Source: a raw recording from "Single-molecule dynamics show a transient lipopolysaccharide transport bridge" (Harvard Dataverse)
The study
The authors film bacteria (inferred to be live Escherichia coli) with one dye-labelled subunit of the machine, LptA, B, C, D or E, which carries LPS from the inner to the outer membrane. Some other recordings use arabinose induction of LptC variants or LpxC inhibition, with controls.

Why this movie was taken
It is one of many Figure 1 recordings made for tracking single subunits. Yellow to white: LptA, the periplasmic subunit (tag and dye unknown). Blue: cell bodies from one inverted phase-contrast still taken about 15 s earlier and repeated in every frame, so it cannot show change and may be offset. Cells are untreated, with no stimulus. TIRF lights only the side of each cell next to the coverslip. 150 frames, 0.10 s apart, 0 to 15.2 s of a 41 s recording; spot-rich 30.7 µm crop, 0.080 µm per pixel. Smoothed, background-subtracted, fixed contrast with the brightest objects saturated; no bleach or drift correction. Spots can vanish by bleaching, blinking or leaving the lit zone; some may be dye stuck to the glass.

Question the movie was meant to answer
Where do LptA spots appear relative to the cells, and how does each behave over time: does it move, stay put, or disappear?

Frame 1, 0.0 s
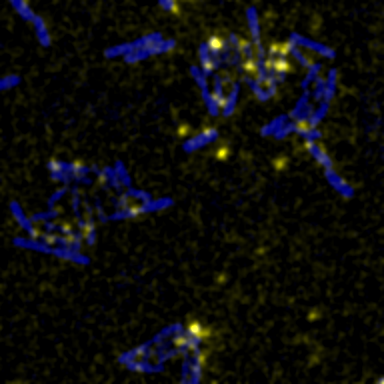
These bacteria, probably E. coli, must keep supplying lipopolysaccharide (LPS) to the outer leaflet of their outer membrane. Other work shows that LptB, an ATPase, works with LptF and LptG to pull LPS from the inner membrane and push it through LptC onto LptA, whose stacked β-jellyroll folds form a greasy groove across the periplasm to the LptD-LptE translocon. An LptA joined into such a bridge should be held nearly still, because outer-membrane proteins barely diffuse, whereas unbound LptA should roam the periplasm and blur within about a tenth of a second. Tracking therefore asks whether each LptA stays bound, moves or lets go.

At this moment labelled LptA forms compact foci in or beside many cells, especially in the crowded clusters, while several cells, including the small group of aligned rods, show almost none. That patchiness probably reflects sparse labelling and shallow illumination rather than cells lacking LptA, which is essential. Compact foci suit slow, possibly bridged molecules, though one frame cannot show movement. The brightest may hold several LptA copies or aggregated dye. Distinct foci also lie on bare glass around the isolated short rod; these are probably stuck dye or shed protein, so immobility alone will not prove a working bridge.

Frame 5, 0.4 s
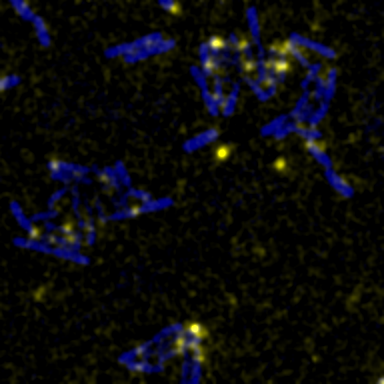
Many LptA molecules are being held in place: the strongest foci in the crowded upper group and at the upper corner of the lowest group keep their positions for 0.4 s. A small, free periplasmic protein should wander on the order of a micrometre in a single 0.1 s exposure, so these copies are anchored to something. A bridge pinned to the LptD-LptE translocon would do this, but so would aggregation or attachment to the glass, as the two steady foci beside the isolated rod show.

Other LptA signals end. The focus on that rod's edge drops out abruptly between 0.2 and 0.3 s, with no visible slide along the cell. LptA leaving a bridge and blurring into the periplasm could look like this, but an off-cell focus nearby fades at almost the same time, where no bridge can exist. Bleaching or blinking is therefore at least as likely. The fainter foci in the V-shaped cell pair dim more gradually, which may reflect several copies or slight motion, while a weak focus at the chain junction keeps roughly constant strength.

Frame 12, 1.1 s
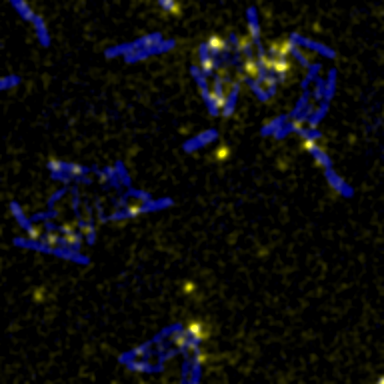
LptA gives one clear episode of slow movement while the strongest anchored copies stay put. In the far cell of the chain, a compact LptA focus seen at 0.5 s lies about 0.4 µm nearer the junction at 0.6 s and another 0.3 µm on at 0.7 s, then dims there by 0.8 s. Because one compact focus is seen at a time, a single copy drifting along the cell is the simplest reading. Free periplasmic LptA should blur over such a distance, so this copy was probably tethered to something mobile, perhaps LptB2FGC in the inner membrane; neighbours blinking in turn remain possible.

Elsewhere LptA becomes detectably held. The chain-junction focus about doubles in brightness at 0.5 s and stays through 1.1 s, and the V-shaped pair regains a focus from about 0.8 s. Roaming LptA joining a bridge could produce this, but so could a dye leaving a dark state.

The glass supplies the caution: one stuck focus fades between 0.8 and 1.0 s, while another appears about 3 µm from the lowest cells by 1.0 s and strengthens. Label landing or blinking can thus mimic both binding and release without any Lpt machine.

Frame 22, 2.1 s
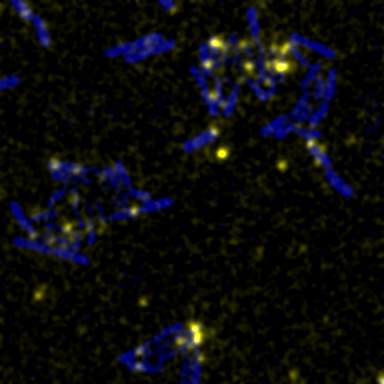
LptA now shows another hint of mobility, although most bright copies remain anchored. On the isolated short rod, dark at 1.1 s, an elongated LptA signal lies near midcell at 1.7 to 1.8 s, is nearly absent at 1.9 to 2.0 s, then is compact at one pole, about 1 µm away, by 2.1 s. An unbound LptA blurring and then being caught at a bridge would give this sequence, but so would separate molecules blinking on, and a single frame at the pole cannot show lasting capture.

Elsewhere, copies behave independently. In the aligned rods, LptA marks one end from 1.6 to 1.9 s, then is lost. In the V-shaped pair, one of two neighbouring foci is lost by 1.3 s while the other holds through 2.1 s. Beside the steady corner focus of the lowest group, a second emerges around 1.9 s, roughly 0.7 µm away, while the first stays; this suggests another copy becoming visible rather than the anchored one sliding. The chain junction dims but keeps its position.

The glass-bound focus near the lowest group also vanishes by 1.3 s, so loss alone still cannot mean unbinding.

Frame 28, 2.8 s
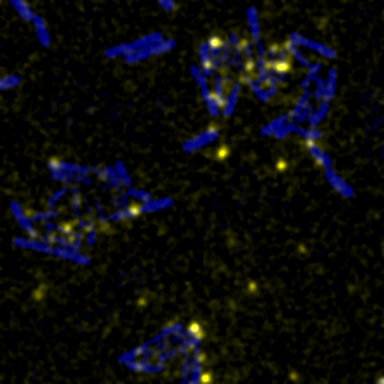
LptA at the pole of the isolated short rod is probably being held repeatedly or continuously rather than just passing through. Its focus dims at 2.2 s and almost vanishes at 2.3 s, then returns within about 0.3 µm of its earlier place and persists from 2.4 to 2.8 s. One anchored copy that blinked would explain this; so would one copy leaving and another binding nearby. The persistence strengthens the case for retention after the smeared signal, but does not show that a bridge did the holding.

In the V-shaped pair, a second LptA focus re-emerges by 2.6 s about 0.6 µm from the steady one and remains, with no sign of the first sliding there. Beside the lowest cells, a bright focus appears only at 2.8 s, too late to judge its hold.

Anchoring still dominates in the upper cluster. On bare glass, one focus emerges at 2.3 to 2.4 s and another fluctuates in place, so brightness changes alone cannot report bridge assembly.

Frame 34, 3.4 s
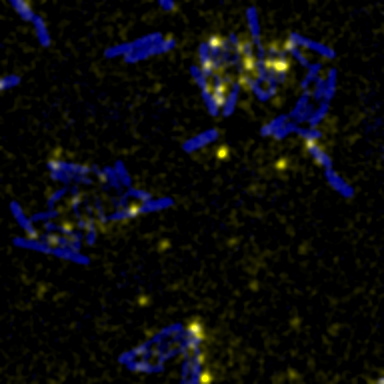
LptA now shows both brief and longer stays. On the isolated short rod, the polar focus holds through 3.1 s, weakens at 3.2 s and is gone by 3.3 s, so this copy was visible there for about 0.8 s. Unbinding into the periplasm would end it this way, but so would bleaching; no outward track is seen.

In the aligned rods, LptA is again visible at the end that briefly lit before 2 s. It is bright there at 3.1 s, and a second focus lies about 1.4 µm inward at 3.2 to 3.3 s while the end stays dimly lit; the inward one is lost by 3.4 s. Because both coexist, two copies blinking or being caught fit better than one LptA hopping. In the V-shaped pair, the upper focus is lost by 3.2 s while the lower holds; signal then stretches along the cell at 3.3 s and resolves into two foci by 3.4 s, suggesting local movement or overlapping copies.

The bright focus beside the lowest cells, new at 2.8 s, stays in place throughout, so it is anchored, though possibly to glass.

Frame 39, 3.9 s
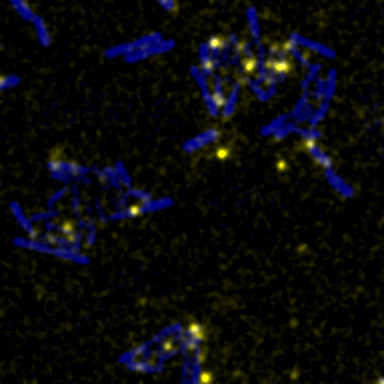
LptA in the near chain cell stays held, and what looks like movement there is better explained by a second copy. A focus keeps its place near midcell from 3.4 s; signal broadens along the cell at 3.7 s, and a second maximum lies about 0.5 to 0.6 µm farther from the junction at 3.8 to 3.9 s while the first is still present. One molecule cannot form both maxima unless it moves between them during an exposure, so another copy briefly caught or switched on fits best. The junction focus stays put, which argues against stage drift.

Other stays are brief. In the lowest group, LptA appears abruptly at 3.6 s, holds its position and weakens by 3.9 s. The aligned rods show compact foci only from 3.5 to 3.7 s. The V-shaped pair loses one of its two foci by 3.5 s while the other holds, so the two do not behave as a unit. Off-cell foci are also fading, so these endings still cannot be assigned to unbinding.

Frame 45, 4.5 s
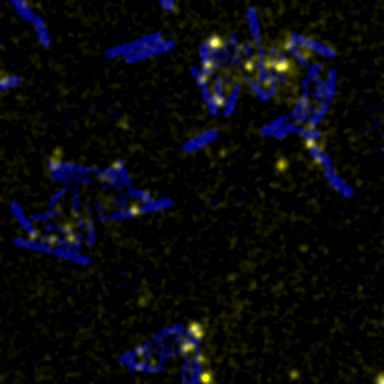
LptA in the near chain cell remains at one site: the second maximum is gone by 4.0 s, and the remaining focus stays within about 0.1 µm through 4.5 s while the junction focus also holds. A fixed bridge would do this, as would any other anchor; nothing here requires a copy roaming back along the cell. The second copy's short visit could be release, bleaching or blinking.

In the V-shaped pair, the lower focus persists while hazy signal drifts beside it at 4.2 to 4.3 s, and a compact focus appears on one outer cell at 4.4 to 4.5 s. That may be a free LptA being caught, but no track joins the two. In the lowest group, one LptA focus is lost at 4.0 s and another is clear at 4.5 s.

The bright glass-bound focus beside the isolated rod holds until 4.4 s, then vanishes in one step: abrupt loss without any bridge.

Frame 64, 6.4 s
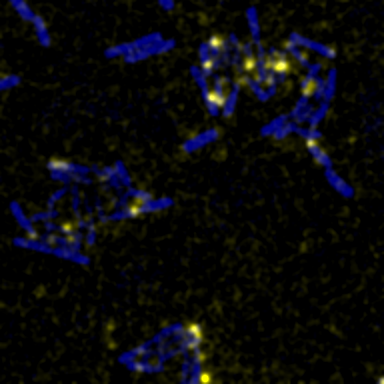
LptA is again visible at a site it occupied earlier. In the V-shaped pair a second focus returns by 5.0 s, roughly 0.6 µm from the one held since 2.6 s, and both hold through 6.4 s. Repeated return to about the same spacing suggests one anchored copy that blinks, or a bridge site that rebinds LptA; the movie cannot separate these.

In the dense cells between the upper cluster and the chain, a focus appears by 4.8 s, then from 5.8 s brightens and stretches as signal alternates between two sites about 0.5 µm apart, so a second copy arriving nearby fits better than free diffusion. At one end of the rod on the upper cluster's edge, LptA appears at 6.1 s and stays to 6.4 s, the start of a polar stay.

The near chain cell keeps its focus in place. In the lowest group, the focus inside the corner one holds until 5.9 s and is gone by 6.1 s, while the corner copy stays. A glass focus beside the chain also vanishes between 4.8 and 4.9 s, so bleaching could explain either loss.

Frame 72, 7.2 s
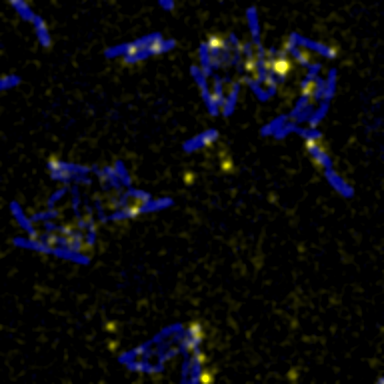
LptA is becoming visible at new cell sites and then staying there for several frames, while other anchored copies are lost. In the aligned rods, dark at 6.4 s, LptA appears by 6.7 s and keeps its position through 7.2 s, a longer stay than the brief visits seen there earlier. A second focus appears nearly 2 µm away at 7.2 s while the first remains, so it is a separate copy. On the isolated rod, a focus emerges at 6.7 s along the edge and weakens in place by 7.2 s. Capture by a bridge would explain these arrests, but a focus lights up on nearby glass at the same moment and holds equally still.

In the V-shaped pair, the two adjoining LptA foci end separately: the upper drops sharply between 6.5 and 6.7 s, while the lower, held since 2.6 s, persists to 6.9 s and is lost in one step by 7.0 s. A weak signal lingers at the upper site. Such independent losses fit individual copies bleaching or unbinding. In the right-hand part of the upper cluster, the strongest focus brightens in place at 7.2 s, perhaps as another copy joins or turns on.

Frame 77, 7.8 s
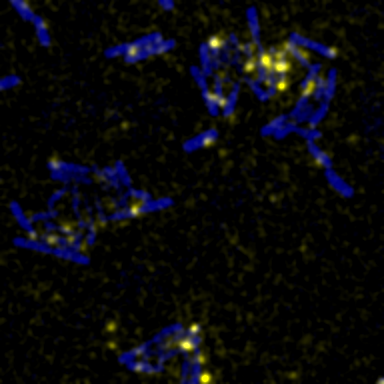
A long-held LptA disappears while other copies come into view as compact, slow foci. The chain-junction focus, seen at the same site since about 0.5 s, persists to 7.4 s and is nearly gone by 7.5 s, with no visible track away. A bridge letting go would look like this, but two stuck foci on glass near the isolated rod also vanish between 7.3 and 7.7 s, so bleaching remains just as plausible.

In the upper cluster, the strongest focus dims after 7.3 s without disappearing, consistent with several LptA copies of which some went dark. A new focus about 1.5 µm away is bright by 7.5 s and holds through 7.8 s; the first stays put, so this is probably another copy captured or switched on. Further bright foci, there and inside the lowest group's corner, sharpen only at 7.8 s, too late to call captures. On the isolated rod, the edge focus holds its place at the reduced level it reached by 7.2 s, favouring retention.

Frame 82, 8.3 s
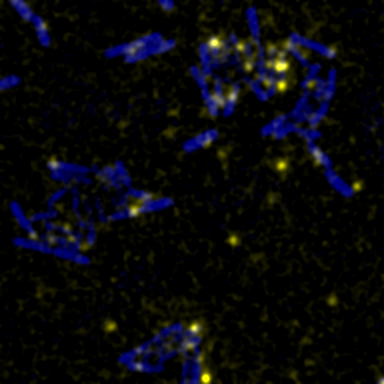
Several LptA stays end without visible movement, while one signal proves to be more than one copy. In the upper cluster, a very bright focus vanishes between 7.8 and 7.9 s while its close neighbours hold; in the adjacent dense rods one of two foci about 0.5 µm apart drops out then too, leaving a compact remnant that persists. Such independent losses fit single copies bleaching or unbinding. The bright focus inside the lowest group's corner, clear at 7.8 s, lasts to about 8.1 s, then fades in place.

In the near chain cell, a new LptA maximum appears at 8.0 s about 1 µm nearer the junction while the long-held one remains, and the new one dominates by 8.1 s. It is therefore a second copy, caught or switched on in the part of the cell next to the site just vacated at the junction. The aligned rods also briefly show a second focus about 2 µm from the first.

Three foci appear on bare glass by 8.2 s, and another just beyond the chain's end at 8.3 s, so sudden appearance still cannot mean capture by a bridge.

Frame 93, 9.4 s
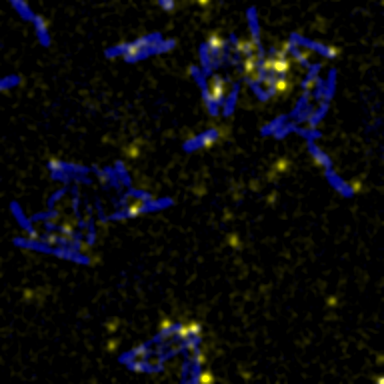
LptA becomes concentrated in the V-shaped pair below the upper cluster. Its signal is hazy and spread over two cells at 8.3 to 8.5 s, gathers in the gap between them by 8.7 s, is compact and bright at 8.8 s, then stays within about 0.7 µm through 9.4 s while stretching lengthwise. Roaming LptA caught one copy after another would give this sequence, but so would several copies switching on. The stretching suggests two neighbours or confined wandering, not one rigid bridge. The pair's earlier lower site, seen again at 8.4 s, is dark by 9.0 s.

In the lowest group, a new focus appears on the cell edge at 8.8 s, about 2 µm from the corner copy, and holds; a third joins between them by 9.1 s. The corner copy dims at 8.7 s but recovers, so these are separate molecules.

On the isolated rod, LptA has kept its edge site since 6.7 s, with fluctuating brightness: the longest stay there yet. On glass, one bright focus lasts only from 9.0 to 9.3 s, so brief stays need not mean brief binding.

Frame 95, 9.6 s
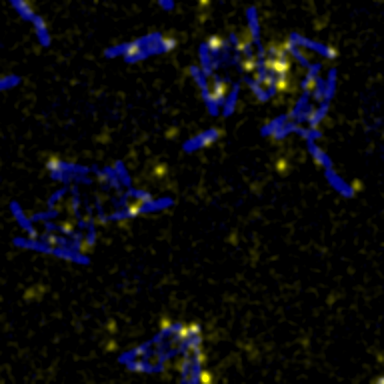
Most anchored LptA copies simply stay put over these 0.2 s, including those on the lowest group and the strongest in the upper cluster. The clearest change is in the aligned rods: LptA appears faintly at the far end at 9.5 s and is brighter at 9.6 s, nearly 3 µm from the existing focus, which dims briefly but remains. This is therefore a second copy, probably newly held or newly fluorescent, and not the first one relocating. Its stay is too short to call capture by a bridge.

In the V-shaped pair, the elongated LptA signal bends into two unequal maxima within the same small area, favouring neighbouring copies over one rigid bridge. The isolated rod's LptA weakens in place.

The glass offers a useful warning: one focus vanishes by 9.6 s and another appears about 2.5 µm away, mimicking a hop, but both coexist at 9.5 s, so they are separate labels.

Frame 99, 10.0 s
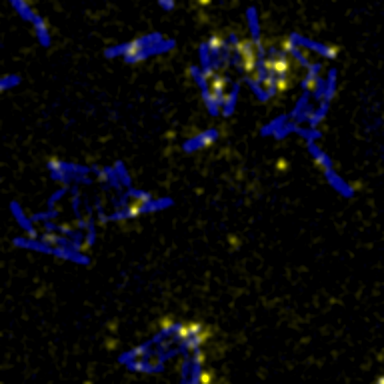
LptA in the upper cluster now gives a signal that looks mobile rather than anchored. Two foci there, about 1.7 µm apart, were already in place at 9.6 s; signal begins to spread between them at 9.9 s and forms a streak joining them at 10.0 s. An unbound or loosely tethered copy moving during the exposure would do this; a row of copies switching on would look similar. The two foci at its ends are not themselves moving.

In the V-shaped pair, the elongated signal breaks up: one compact LptA focus persists while dimmer signal lies on both arms by 9.9 s. This strengthens the case for several copies, since one molecule cannot occupy two cells.

The aligned rods' far-end copy dims at 9.7 s and is gone by 9.8 s, so it was only a brief stay, while the other focus remains. On the isolated rod, LptA rebrightens at its edge site by 9.8 s, extending retention there to about 3.3 s.

A bright glass-bound focus vanishes in one step after 9.7 s, so brief stays still need not mean unbinding.

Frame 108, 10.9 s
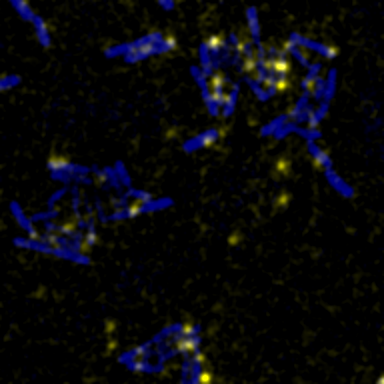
An LptA copy anchored since the first frame is lost. At the lowest group's upper corner, the bright focus that had held within a few hundredths of a micrometre for 10 s is strong at 10.0 s and gone by 10.2 s. One neighbour, about 0.9 µm away, holds to 10.6 s, then dims and reappears weaker some 0.4 µm off; the edge focus beyond it goes by 10.9 s, while signal gathers about 1 µm inward. Separate timing fits copies bleaching or unbinding one by one; no track connects them.

In the upper cluster, the streak is gone by 10.2 s, but the two foci it joined remain as before; the lower one holds to 10.8 s and blurs by 10.9 s. The streak was therefore a brief extra signal, not a roaming copy seen to be captured. In the aligned rods, the focus held since 6.7 s is lost by 10.4 s, and LptA is clear at the far end again by 10.9 s, suggesting a reused end or blinking.

On the isolated rod, retention at the edge reaches about 4.2 s. Yet a glass focus that appears by 10.6 s also stays still, so stillness does not identify a bridge.

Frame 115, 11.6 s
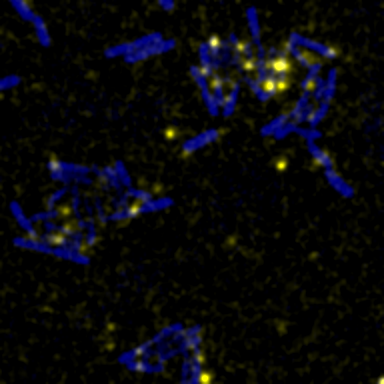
The longest LptA stay on the isolated rod now ends. The copy at its edge keeps its position through 11.2 s, weakens and is gone by 11.4 s, closing about 4.5 s of retention with no track away. Weak signal appears at the opposite end, about 2 µm off, only at 11.6 s, too faint and late to show that a released copy was recaptured. A glass focus near the chain disappears over the same step, so bleaching explains the loss as well as unbinding does.

In the upper cluster, LptA brightens sharply at 11.5 s about 1 µm from a steady neighbour and holds at 11.6 s. Faint signal was already there, and the neighbour stays, so a copy was probably captured or switched on rather than shifted. A glass focus near the isolated rod brightens at the same moment, without any bridge.

The aligned rods' far-end copy fades by 11.2 s, and LptA flashes about 0.7 µm inward of it in a single frame at 11.3 s: more brief stays. In the lowest group, the inward signal goes first and the remaining copy near the upper corner by 11.6 s, so the two end independently.

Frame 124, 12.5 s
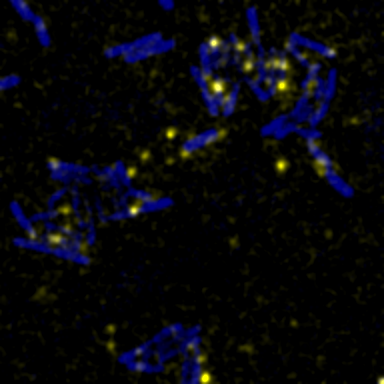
LptA in the upper cluster gives another sequence resembling capture, in the V-shaped pair facing the isolated cell. Its signal there is weak at 11.6 s, hazy across both cells at 11.8 s, gathers lengthwise by 11.9 s, then stays bright within a few tenths of a micrometre from 12.0 to 12.5 s. A roaming copy joining a bridge fits, but a weak focus already marked that site, so another copy switching on beside it also fits.

The cluster's strongest LptA site, bright since the first frame, drops in one step between 12.4 and 12.5 s, leaving dimmer maxima around it. Several copies were probably there and the main one was lost, by unbinding or bleaching. A focus about 1.4 µm away, held since 7.5 s, stays, while its neighbour about 1 µm from it goes by 12.2 s.

On the isolated rod, the polar LptA that looked too faint to judge at 11.6 s is retained through 12.5 s, when signal also marks the opposite pole, so these are probably separate copies. A glass focus present throughout holds just as still.

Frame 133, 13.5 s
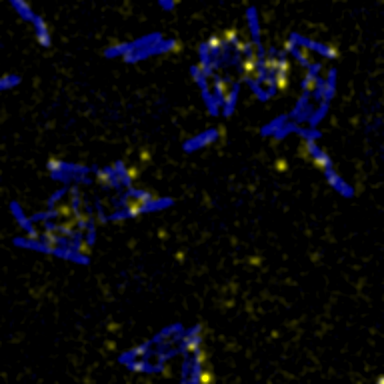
LptA in the V-shaped pair facing the isolated cell stays held, then is lost. After a brief dimming at 12.6 s, its bright focus returns to the same place and remains through 13.4 s, about 1.4 s since it first became compact, but by 13.5 s only weak signal is left along one rod. A bridge releasing LptA would end this way. Yet the bright focus on glass near the isolated rod drops almost simultaneously, nearly gone at 13.3 s and absent at 13.5 s, so bleaching remains an equal explanation.

The upper cluster's formerly strongest site stays dim throughout, while the copy 1.4 µm away holds. At the cluster's top edge, LptA newly appears by 12.6 s about 1.3 µm from a steady neighbour and holds through 13.5 s, so this is probably another copy captured or switched on. On the isolated rod, LptA at the pole away from this cluster is gone by 12.6 s, while weak signal lingers at the other, supporting separate copies. In the lowest group, hazy signal becomes compact by 13.5 s close to the inward site seen at 10.9 s, too late to call capture.

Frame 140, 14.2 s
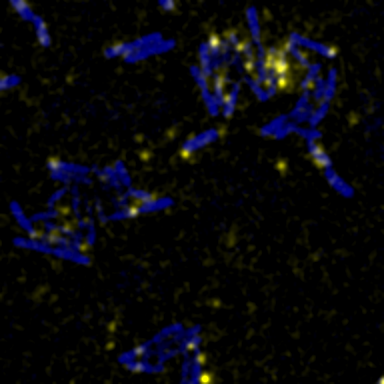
LptA is again bright at the upper cluster's strongest site, which had been dim since 12.5 s. The copy about 1.4 µm away, held since 7.5 s, keeps its place while signal extends about 1.2 µm along from it at 14.0 s; this separates into a second maximum by 14.1 s, which lies at the earlier site by 14.2 s, surrounded by haze. Because the first focus never leaves, this is not one LptA sliding; a copy rebinding at a reused site, or neighbouring dyes recovering, fits better.

On the isolated rod, LptA abruptly reappears at the pole it vacated by 12.6 s, within about 0.1 µm of its earlier position, compact at 14.1 and 14.2 s, with no track leading in. A reused binding site or one blinking copy would explain it. In the aligned rods, LptA fades from one end by 14.1 s as signal appears at the other, nearly 5 µm away, so these are probably separate copies.

At the cluster's top edge, the copy that appeared by 12.6 s is lost after 13.9 s, while its steady neighbour remains. Glass foci fade over the same interval, so bleaching could still account for that loss.

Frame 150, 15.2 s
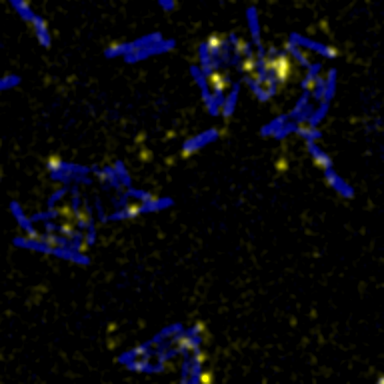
LptA is lost from one long-held site in the right-hand part of the upper cluster as the neighbouring strongest site brightens again. The lower focus, held since 7.5 s, dims at 14.3 s and dissolves into dim streaks by 14.4 to 14.5 s; the upper one becomes compact and very bright by 14.7 s, then stretches lengthwise by 15.1 to 15.2 s. Both had been lit together at 14.2 s, so separate copies blinking or rebinding in a crowded spot fit better than one LptA changing place.

In the V-shaped pair facing the isolated cell, LptA is weak and streaked along one rod at 14.5 s, then resolves by 15.0 to 15.2 s into two compact foci about 0.6 µm apart. This suggests neighbouring copies newly held or fluorescent, one of them at the site lost at 13.5 s.

On the isolated rod, polar LptA stays in place for about 1 s, then weakens. The opposite pole lights up briefly at 14.9 s while the first remains, so these are separate copies. A glass focus near the chain holds throughout, and a faint one near the isolated rod appears only from 14.6 s, so neither long nor brief stays can be assigned to bridge binding or release.

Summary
LptA links inner-membrane LptB2FGC, through LptC, to outer-membrane LptD-LptE, so LPS can cross the periplasm (PMC9972910). Bridged LptA should stand nearly still, while free LptA should blur within one exposure.

Most visible LptA behaved as anchored. Several sites in the upper cluster and left-hand group stayed lit from 0 to 15.2 s and wandered by less than 0.1 µm. Other long holds ended: the lowest group's corner at 10.0 s, the chain junction at 7.4 s, and the upper cluster's strongest site at 12.4 s, which was bright again from 14.1 s. Shorter stays included about 0.8 s at the isolated rod's pole (to 3.1 s) and about 4.5 s at its edge (6.7 to 11.2 s). Most endings showed no outward track.

Few signals looked mobile. The clearest is a compact focus in the far chain cell that shifted about 0.7 µm toward the junction from 0.5 to 0.7 s. A smear before the isolated rod's polar focus (1.7 to 2.1 s) and a one-frame streak in the upper cluster (10.0 s) are less certain. Apparent shifts in the near chain cell were two coexisting copies. Foci on glass appeared, stayed still and vanished too, so none of these events identifies bridge assembly or release by itself.

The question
Partly answered. LptA foci lie along cell edges, at poles and especially within crowded clusters, and were about twelve times denser in cell groups than on bare glass; the still cell outline may be offset. Most stay put: only about 3% of frame-to-frame steps in cell groups exceeded 0.25 µm, none on bare glass, against about 13% by the same measure in an LptC recording from this study. Many disappear in place. Clear travel is rare, with one good candidate. The cause of disappearance is not established: complete stays lasted a median of about 0.6 s both in cell groups and on glass, and overall signal fell, so dye loss could set them. Fast free LptA would be largely invisible here, so its share is unknown.

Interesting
1. LptA sites are reused. The isolated rod's pole away from the upper cluster lit from 11.6 to 12.5 s and again from 14.1 s, within about 0.1 µm. This could mean LptA rebinding a surviving partial bridge, or blinking. Reuse is fairly sure, its cause is not: a glass focus beside the chain vanished at 4.9 s and was back at 8.2 s. Compare fixed cells, and co-image LptD.

2. Some LptA is held at cell ends: one rod at the upper cluster's edge kept a polar focus from 6.1 s to the end, about 9 s. Slowly renewed polar envelope might retain LptA, but shallow illumination and few cells make this tentative. Map many foci against pole age and outer-membrane dye.

3. The brightest, longest-lasting foci sit in crowded cells. The strongest fell to dim neighbouring maxima at 12.5 s and later recovered. They may be grouped bridges, aggregates or overlapping cells. Several copies per focus is likely; grouping of bridges is a guess. Count bleaching steps in separated cells, and test an LptA mutant unable to bind LptC.

